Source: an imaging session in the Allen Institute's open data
# The deep visual cortex cells that come on when a mouse settles down

About half a millimetre down in this mouse's primary visual cortex, two populations of excitatory cells lay mixed together. Four cells in five behaved as visual neurons are expected to: most were selective for what was on the screen, and they worked best while the animal ran. The remaining fifth were a little less active than their neighbours during running and changed little when the mouse first stopped. Then, over tens of seconds of stillness, their large calcium transients became three times as frequent, until they supplied half of all the activity measured in cells.

I call them rest cells, although the name misses one thing. Twice, in mid-run, the kind of stimulus changed and these same cells erupted for about ten seconds. They seem to report the condition of the surrounding network more than the content of the image.

## The circuit and the experiment

The cells lay 434 to 514 µm below the surface, which is probably the upper part of layer 5. From other work, this layer is a main output of cortex. Some of its pyramidal cells project to other cortical areas and the striatum. Others, with thick dendritic tufts and a tendency to fire bursts, project to the thalamus, midbrain and brainstem. The calcium indicator used here, GCaMP6s, was expressed in excitatory cells generally and does not tell these classes apart.

The recording is one hour of the Allen Institute's V1 Deep Dive, from a five-month-old male with no task to perform. Six planes were each imaged six times a second. The screen showed drifting gratings, either full-screen or in a 30° patch, as well as sparse light and dark spots, natural pictures, a film and plain grey. The mouse ran for 52% of the time, typically at 40 cm/s. It also spent 13 minutes in what I call long rest, more than 40 seconds after its last movement on the wheel.

Many cells showed up in several planes, and the 760 outlines reduce to 357 distinct cells, a sample that favours active cells and may include some thick dendrites. Activity below means the percentage rise in a cell's fluorescence after removing the glow of the neuropil, the mesh of axons and dendrites around it. The indicator favours bursts, so a silent cell may still be firing single spikes.

## One cell in five belongs to a separate group

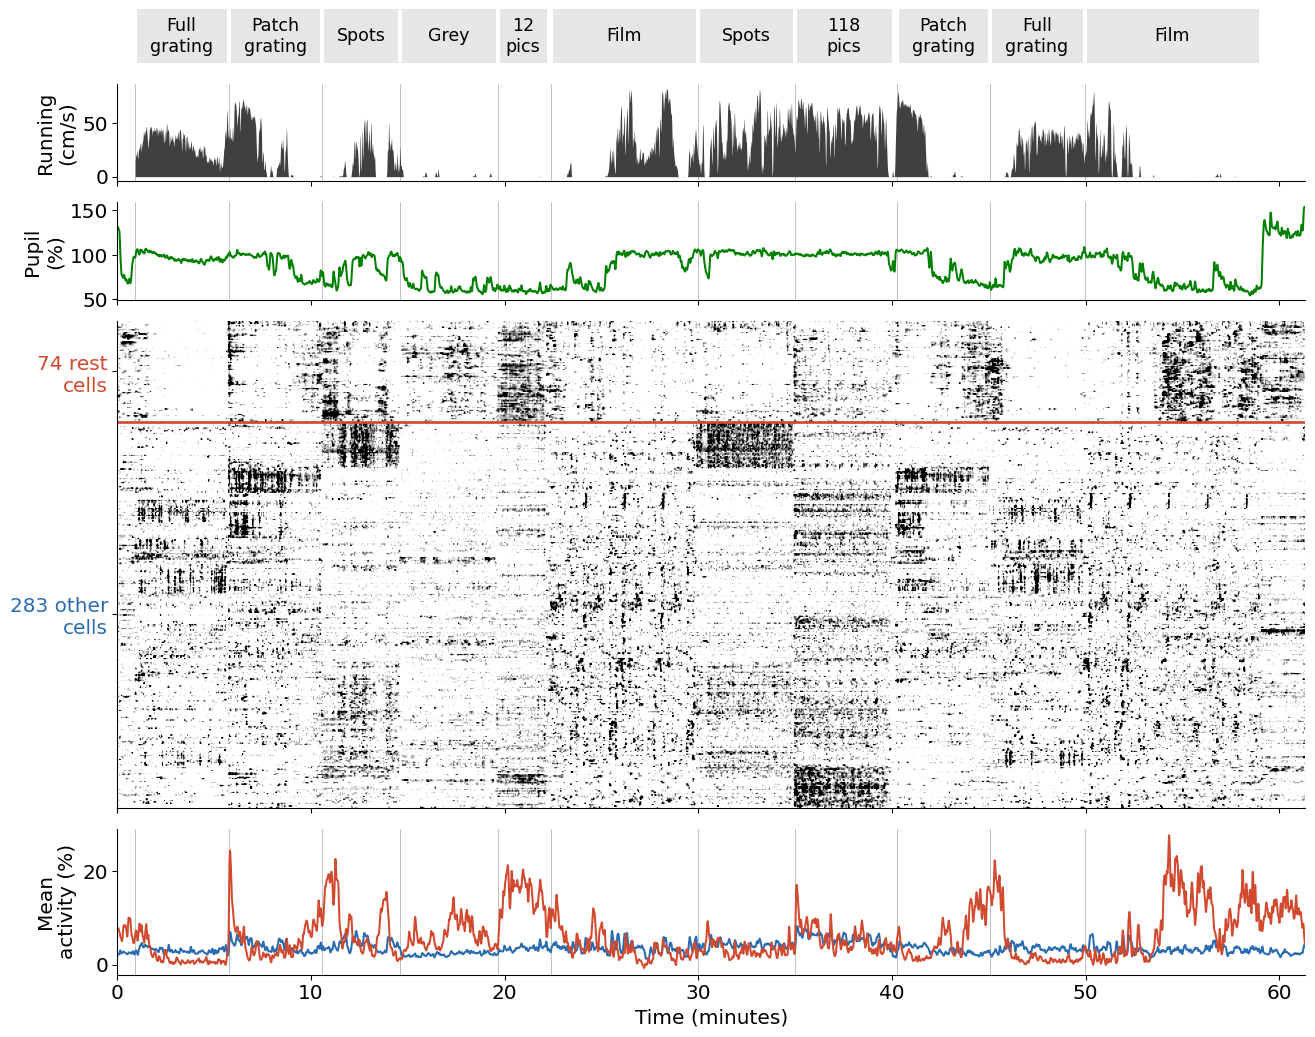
Each row in the figure is a cell, with darker marks for more activity. The top 74 cells, 21% of the total, wax and wane together. They stand out by their activity alone, without reference to behaviour. A typical member correlated at 0.48 with the rest of the group, and a typical non-member at −0.03, with few cells in between. Membership lasted: the first half hour yielded a group of 83 cells and the second a group of 73, with 63 in common.

The rest cells were scattered among their neighbours at similar depths, and distant pairs were almost as correlated as close ones (0.22 against 0.25). Their outlines were of ordinary size. They were brighter, however, and their transients faded more slowly, falling by half in 2.0 seconds against 1.5 seconds in other cells and 1.6 in the brightest of those.

A sharply bounded, intermingled group with its own calcium kinetics suggests a cell type. My guess is that these are the burst-prone cells that project below the cortex, but nothing here shows where their axons go. There is also a duller possibility. Their centres were more often filled with fluorescence, and a heavy load of indicator can both slow a cell's signal and alter its physiology.

## Rest cells take tens of seconds to come on

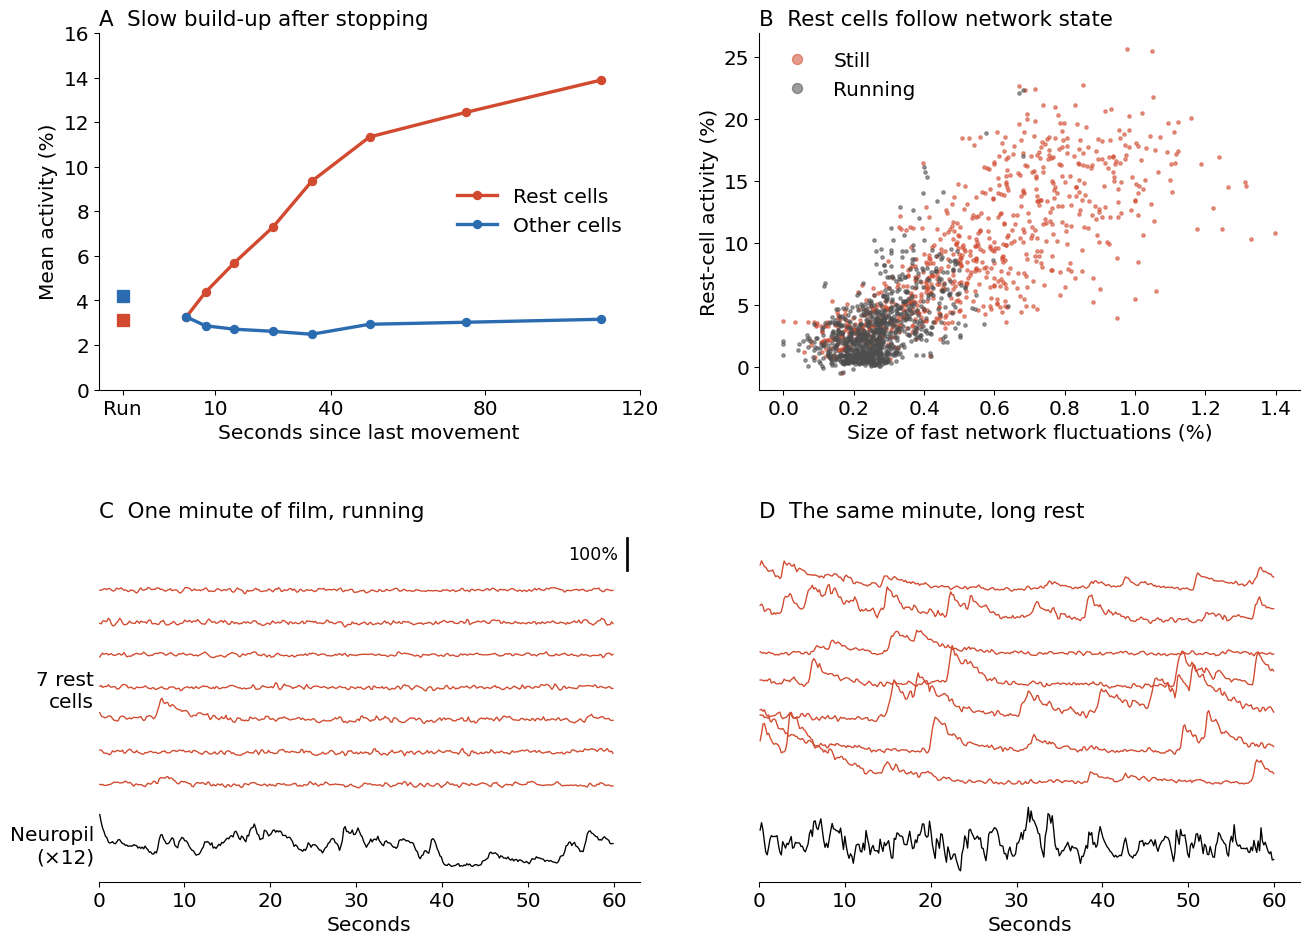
Rest cells averaged 3.1% activity during running and 12.4% in long rest, while the other cells went from 4.2% to 3.2%. Large transients rose from 0.6 to 2.0 per minute in rest cells and halved in the others. The rest cells' share of all activity grew from 16% to 51%. Cells picked out in the first half hour showed the same change in the second, from 3.6% to 13.1%.

Stopping was not enough (panel A). Rest cells stood at 3.3% in the first five seconds of stillness, 7.3% after 20 to 30 seconds and 11.3% after 40 to 60 seconds. The smooth average hides a variable delay: the climb to 8% took anywhere from 10 to 65 seconds, and in two rests of 30 to 40 seconds it never came. The pupil was much quicker. Five to ten seconds after a stop it had completed two thirds of its constriction, when the rest cells had made about a seventh of their climb.

Switching off was faster, and began as the pupil widened a few seconds before the wheel turned. Across nine rests that lasted over 45 seconds and ended in movement, activity fell from about 10% to about 4% by eight seconds after moving.

The stimulus does not explain the rise at rest. Identical stretches of film gave 2.3% during running and 12.6% in long rest (panels C and D show one such stretch). The build-up also happened in front of a grey screen, though it reached only 8.6%. Nor does a shift of focus explain it, since 32 of the 34 rest cells visible in three or more planes brightened in every one. The neuropil was no brighter on average at rest, and other cells with equally strong signals became less active. The episodes came and went throughout the hour, unlike a slow drift.

Other work shows that acetylcholine-releasing axons in cortex stay active throughout locomotion, and that noradrenaline-releasing axons track quick dilations of the pupil (Reimer and colleagues, Nature Communications, 2016). A plausible mechanism is that the effects of these transmitters wear off over tens of seconds, letting the circuit slip into a mode in which these cells burst. Neither transmitter was measured here.

## They follow a fluctuating network more closely than the pupil

As rest deepened, the neuropil changed character. During running it rose and fell smoothly. In long rest it flickered in unison across the field, and its fast fluctuations grew 2.6-fold. The six planes, scanned in turn, together time this flicker finely: it spanned roughly 1.5 to 4 cycles a second and peaked near 3.

The size of this flicker was the best predictor of rest-cell activity (panel B). The correlation was 0.83, against −0.67 for pupil diameter and −0.42 for running speed; records shifted in time rarely exceeded 0.35. The link held on a grey screen (0.65), where the pupil did about as well. It also held for neuropil well away from any rest cell, although their dendrites may contribute even there. After the last stimulus, when the wheel was no longer recorded, the pupil opened to 128% of its running diameter, presumably because the screen went dark. The flicker continued, and the rest cells stayed on at 11.5%. They do not need a small pupil.

The group did not fire as one. Transients tended to start as the distant neuropil surged, but different cells joined different surges, and from second to second two rest cells correlated at only 0.06. What they shared was mainly a slowly changing readiness to fire.

Electrical recordings show that the visual cortex of an immobile mouse falls into a 3–6 Hz rhythm of brief silences and volleys, which vanishes on movement. In sleep, deep layer 5 cells are the first to fire when a silence ends (Senzai and colleagues, Neuron, 2019). In slices, inhibitory Martinotti cells selectively synchronise thick-tufted layer 5 cells through rebound excitation (Hilscher and colleagues, PLoS Biology, 2017). The flicker overlaps the slow end of that rhythm, and the rest cells may likewise be bursting as the network rebounds from silence. Imaging alone cannot show whether they lead or follow, separate drowsiness from light sleep, or exclude the epilepsy-like events seen in some related mouse lines (Steinmetz and colleagues, eNeuro, 2017).

## A change of stimulus can fire them in mid-run

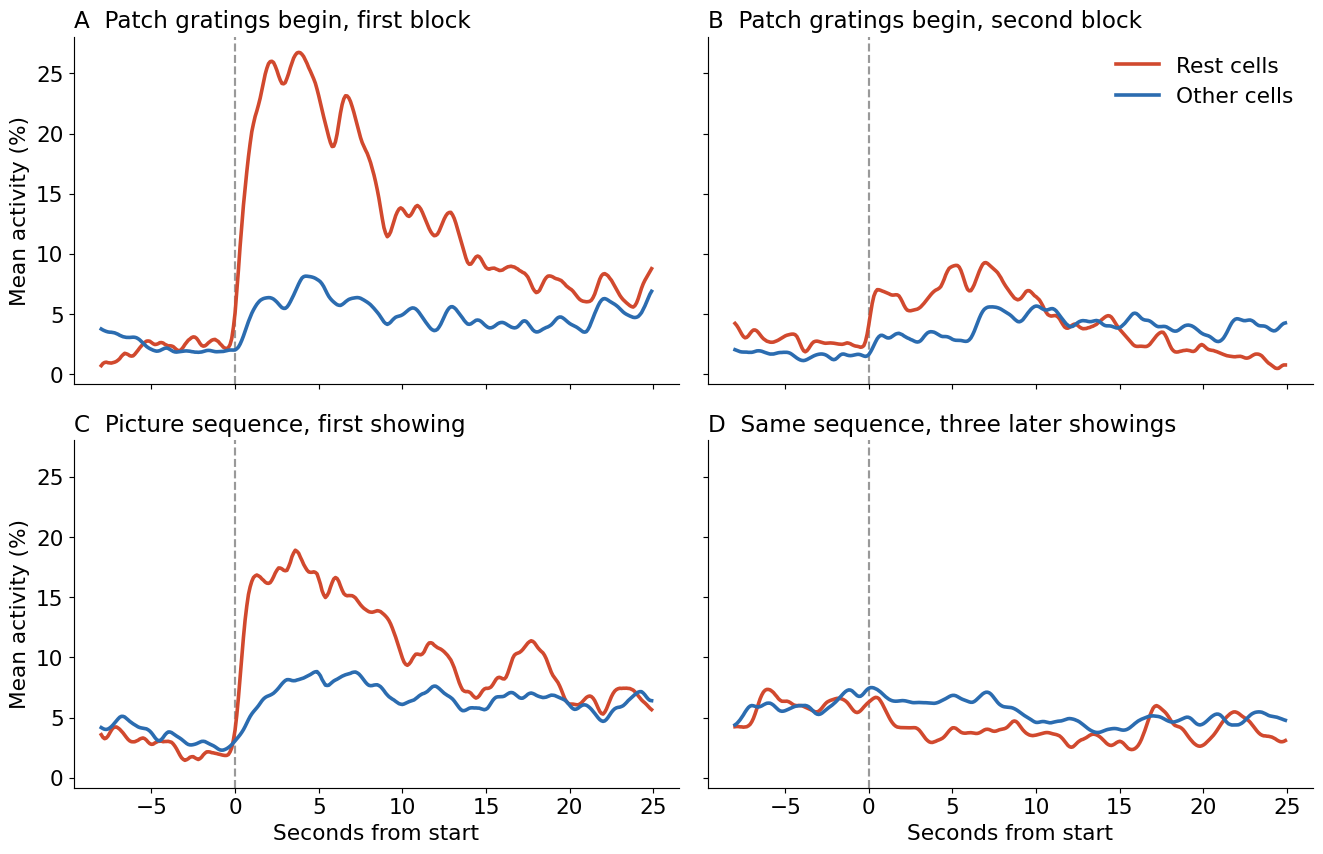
The clearest exceptions to the rule came at two changes of stimulus block, both while the mouse ran with a wide pupil. When the first patch grating followed five minutes of full-screen gratings, rest-cell activity jumped by 21 percentage points. When the 118 natural pictures followed the spots, it jumped by 15. The other cells rose by 4 to 5 points, and those with the strongest signals by about 8. Away from block changes, no five-second stretch of running raised the rest cells by more than about 7 points.

The two eruptions recruited 42 and 32 of the 74 rest cells, and cells that gave more to one gave more to the other (rank correlation 0.53). Each reached half its height in about half a second and fell back to half after nine or ten seconds. The pupil changed by 2% or less, but it was already at its running plateau, so a startle remains possible. The mouse slowed slightly at one change and sped up at the other. The neuropil surged too, but a harsher correction for it still left jumps of 15 and 9 points.

The same images did little later on. The opening patch grating evoked a 19-point response on its first trial and 0 to 3 points on four later running trials. The opening pictures drove the rest cells to 17% at first and to about 4% on each of three repeats. The other cells barely distinguished those showings, at 7.3% against about 6.5%. The second block of patch gratings, which opened with a finer grating, raised the rest cells by only 4 points, even after 15 seconds of grey.

It is tempting to call this a novelty signal, but it rests on two events, and a smaller set of natural pictures had already been shown. The session's very first gratings produced only 2.5 points, and the returns of the spots and the film produced less. The first spots, pictures and film, all met while the mouse was still, added only 2 to 5 points in their first five seconds. My guess is that rest cells burst when input rises abruptly, before inhibition and adaptation catch up. An unadapted stimulus could do that once, and a fluctuating resting network could do it again and again.

## Vision weakens before the rest cells come on

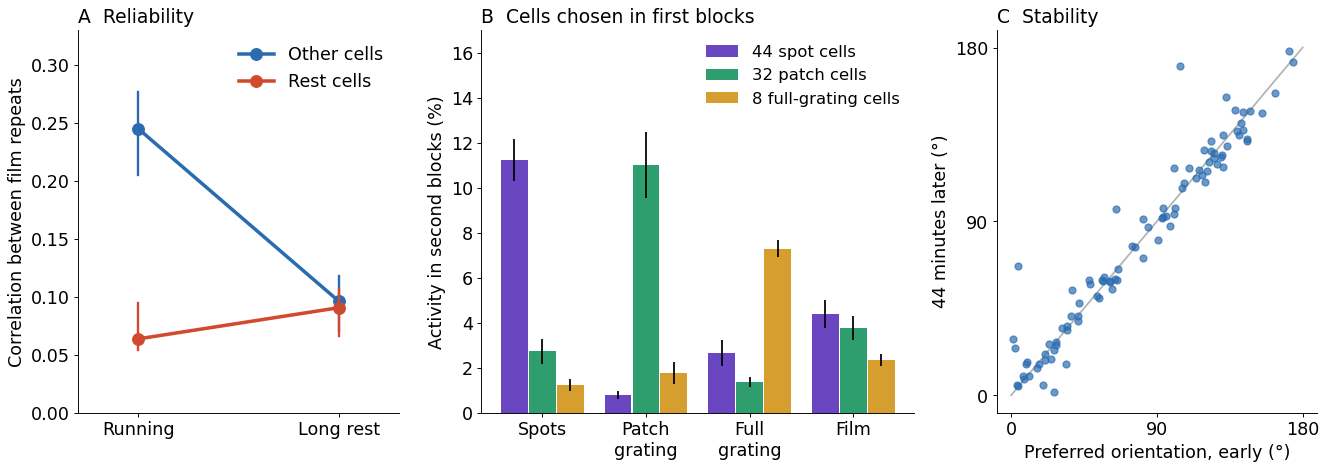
Rest cells were visual, but loosely so. During running they averaged about 2% for full-screen gratings and 6.6% for pictures. Only 24% distinguished among full-screen gratings, against 58% of the other cells, and 8% had a receptive field that the spots could map, against 25%. During running, the rest cells identified which of six orientations was on the screen on 43% of trials. An equal number of other cells managed 74%, where chance is 17%. Still, 80% of rest cells followed the film to a detectable degree.

The other cells were most dependable during running (panel A). For the same stretches of film, a typical cell's response correlated at 0.25 between two running repeats and at 0.10 between two resting repeats, and 84% of cells declined. Wandering gaze was not the main cause, because the gap remained when eye position was matched (0.27 against 0.11). Rest cells were unreliable in both states, at 0.06 and 0.09. Their fourfold rise in activity bought little extra precision about the film.

The loss came early. Among the other cells tuned to patch gratings, the response to the preferred grating was 10.5% during running, 6.0% in the first 40 seconds of stillness and 5.2% in long rest. Eye position accounts for part of this, reducing the advantage of running from about twofold to 1.6-fold, and further in the few most closely matched trials. But responses to full-screen gratings, which depend little on gaze, also halved during the one long rest that overlapped them. The message was weakened but survived: the patch-tuned cells and their neighbours identified the patch's orientation on 72% of running trials and 63% of trials in long rest.

This circuit therefore seems to leave the running state in two steps. Visual gain drops first, and the rest cells come on as the network begins to fluctuate. Stronger visual responses during running are well known, and are usually attributed to neuromodulation and a changed balance of inhibition. The second step would be blurred by any comparison that treats all stillness as one state.

## Different kinds of stimulus engage different cells

Among the 283 other cells, a change of block largely changed which cells were active. Spots, patch gratings, full-screen gratings and film each came in two blocks. During running, 66% of cells favoured the same kind both times, against 26% expected by chance.

The most striking specialists preferred the sparse spots (panel B). Forty-four cells were at least twice as active for spots as for the other three kinds in the first blocks. In the second blocks they averaged 11.2% for spots and 0.8 to 4.4% for the others. Thirty-two of them had a mappable receptive field, compared with 39 of the remaining 239 cells. State mattered too, since their activity during spots fell by more than a third when the mouse stood still. Another 32 cells specialised in the grating patch, averaging 11.0% for it and 1.4% when gratings filled the screen.

The likely mechanism is surround suppression, in which stimulation around a cell's receptive field recruits inhibition. It did not rule the whole population. Of the 172 cells most responsive to gratings during running, about 55 responded at least twice as strongly to the patch, but about 75 responded at least twice as strongly to the full screen. Some of the latter may have had receptive fields that the patch missed.

## Orientation preferences hold through all of this

The two blocks of full-screen gratings began 44 minutes apart, with several swings between running and rest in between. The 93 cells outside the rest group that were orientation-tuned in the first block shifted their preference by a median of only 4°, and 89% stayed within 15° (panel C). They cared about the axis of the stripes far more than their direction of travel. In the second block, motion opposite to a cell's earlier favourite evoked on average 92% as much response as the favourite itself.

One grating left at most a modest trace on the next. Allowing for lingering fluorescence, responses one second after a grating of the same orientation were about 12% smaller than after a different one, a hint of adaptation at the limit of detection. Endings were quiet. Fewer than 5% of cells became more active when a grating disappeared, and most of these were cells that gratings suppressed, so release from inhibition is the likely cause. For full-screen gratings this cannot be separated from behaviour, because the mouse paced itself to them, running at about 38 cm/s during each one and slowing to about 20 cm/s around the end of each gap.

Stable preferences probably reflect fixed patterns of synaptic input, with the animal's state setting how strongly they are expressed. In this one mouse, state also decided which cells dominated the measured activity. If the rest cells do project to the thalamus and midbrain, those targets would receive their strongest bursts from this patch of cortex on two quite different occasions: when the animal has been still for tens of seconds, and at some moments when the scene abruptly changes.

